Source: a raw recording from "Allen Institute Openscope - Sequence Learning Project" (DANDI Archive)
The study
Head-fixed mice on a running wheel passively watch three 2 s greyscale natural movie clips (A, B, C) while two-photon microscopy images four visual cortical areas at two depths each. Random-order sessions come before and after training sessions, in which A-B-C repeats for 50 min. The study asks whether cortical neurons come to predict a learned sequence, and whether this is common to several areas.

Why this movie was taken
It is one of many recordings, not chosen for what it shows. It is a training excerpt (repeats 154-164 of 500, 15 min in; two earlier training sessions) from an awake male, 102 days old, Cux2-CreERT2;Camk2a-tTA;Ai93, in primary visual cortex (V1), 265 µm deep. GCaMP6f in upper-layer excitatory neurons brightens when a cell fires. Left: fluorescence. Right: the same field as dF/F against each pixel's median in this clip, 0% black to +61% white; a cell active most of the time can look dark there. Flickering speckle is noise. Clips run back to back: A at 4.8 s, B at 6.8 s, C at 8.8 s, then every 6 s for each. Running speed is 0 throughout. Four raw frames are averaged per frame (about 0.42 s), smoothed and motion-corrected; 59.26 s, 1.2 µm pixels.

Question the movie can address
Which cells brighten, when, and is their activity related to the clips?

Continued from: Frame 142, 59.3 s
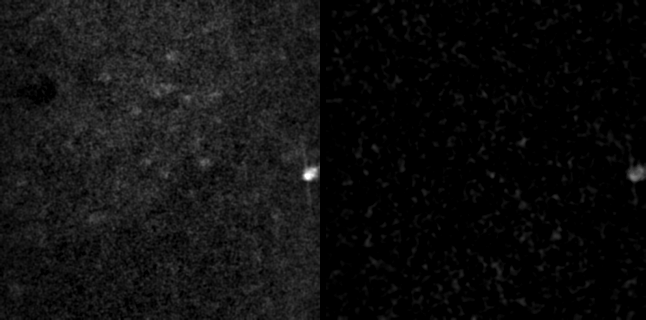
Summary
Upper-layer pyramidal neurons in V1 integrate visual, recurrent and inhibitory input. Their spikes admit calcium, which GCaMP6f reports with a delayed decay. In this still mouse the population fired sparsely, and the active cells kept changing, but some came back. An upper-middle neuron fired at 8.4, 10.5, 16.8, 22.7 and 34.9 s, and the neuron of 2.1 s returned at 8.4 s. Four fired together at 10.1 s. Most signals faded within a frame or two, so these cells probably fired only a few spikes each.

From 15.1 s, a resting-bright neuron at the right edge came to dominate. It burst at 25.2, 27.3, 30.3–30.7, 40.3, 43.7 and 50.0 s, when calcium signal also filled thin processes, probably mostly basal dendrites invaded by spikes, and at 34.5 s with little process signal. The processes emptied before the soma: by 32.8 s only the soma remained bright. It fell below its median after 54 s, then became active again from 58.4 s. Clip switches brought no consistent population response.

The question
The movie answers much of this. Activity is related to the clips, but loosely. Of 60 bodies with at least one clear event, leaving out the right-edge cell, 20 returned at a preferred phase of the 6 s cycle beyond chance (p < 0.01, shuffling each repeat), against 0 or 1 at cycle lengths of 5.5, 6.6 and 7.1 s, and 1 of 120 in a random-order recording of the same mouse. Some may be processes or share neuropil signal. The upper-middle neuron was active around the end of C in five of the first six cycles, then in none of the last four, and it also fired late in B. One lower-right cell fired late in C at 16.4, 22.3, 28.6 and probably 40.3 s. A right-hand cell fired from 0.6 s into B to about 1.2 s into C, on about half the repeats of B. A right-of-centre cell was active late in clips, most often in C. This resembles the sparse, well-timed but unreliable episodes described in V1 for other natural movies (PMC8397750). Other cells do not follow the clips: the right-edge neuron burst in A, B and C, the neuron of 0.0 s fired at three different phases, and the lower-left corner neuron matched only at 24.4 and 30.3 s. Background signal tended to rise midway through B. A fixed order leaves prediction untestable, because a response to a clip and a prediction of it fall at the same phase.

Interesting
1. The right-edge neuron moves from near-silence at 13.4 s to bursts over tens of seconds, without consistently recruiting neighbours. It may have unusual excitability, a fluctuating input or an indicator-related abnormality. Epileptiform events were seen in 1 of 7 mice of this genotype (PMC5604087), but those were widespread events, not one cell. The bursting is clear, the cause a guess. Comparing this cell across sessions, with cell-attached recording in similar cells, would help.

2. Its dendritic signal varies in extent, from none at 34.9 s, when the soma was still bright, to branches reaching far from the soma at 30.7 and 40.3 s. Spike number could set how far calcium becomes detectable, or local dendritic spikes could contribute. I am fairly confident of the variation, but not the mechanism; fast dendritic imaging with somatic recording could separate these.

3. The lower-left corner neuron fades with a time constant near 1.4 s after both its bursts, far longer than most cells here. Continued spiking, or strong calcium buffering by abundant indicator, could explain this. The slow decay is fairly secure; matched spike trains and expression measurements would test the cause.

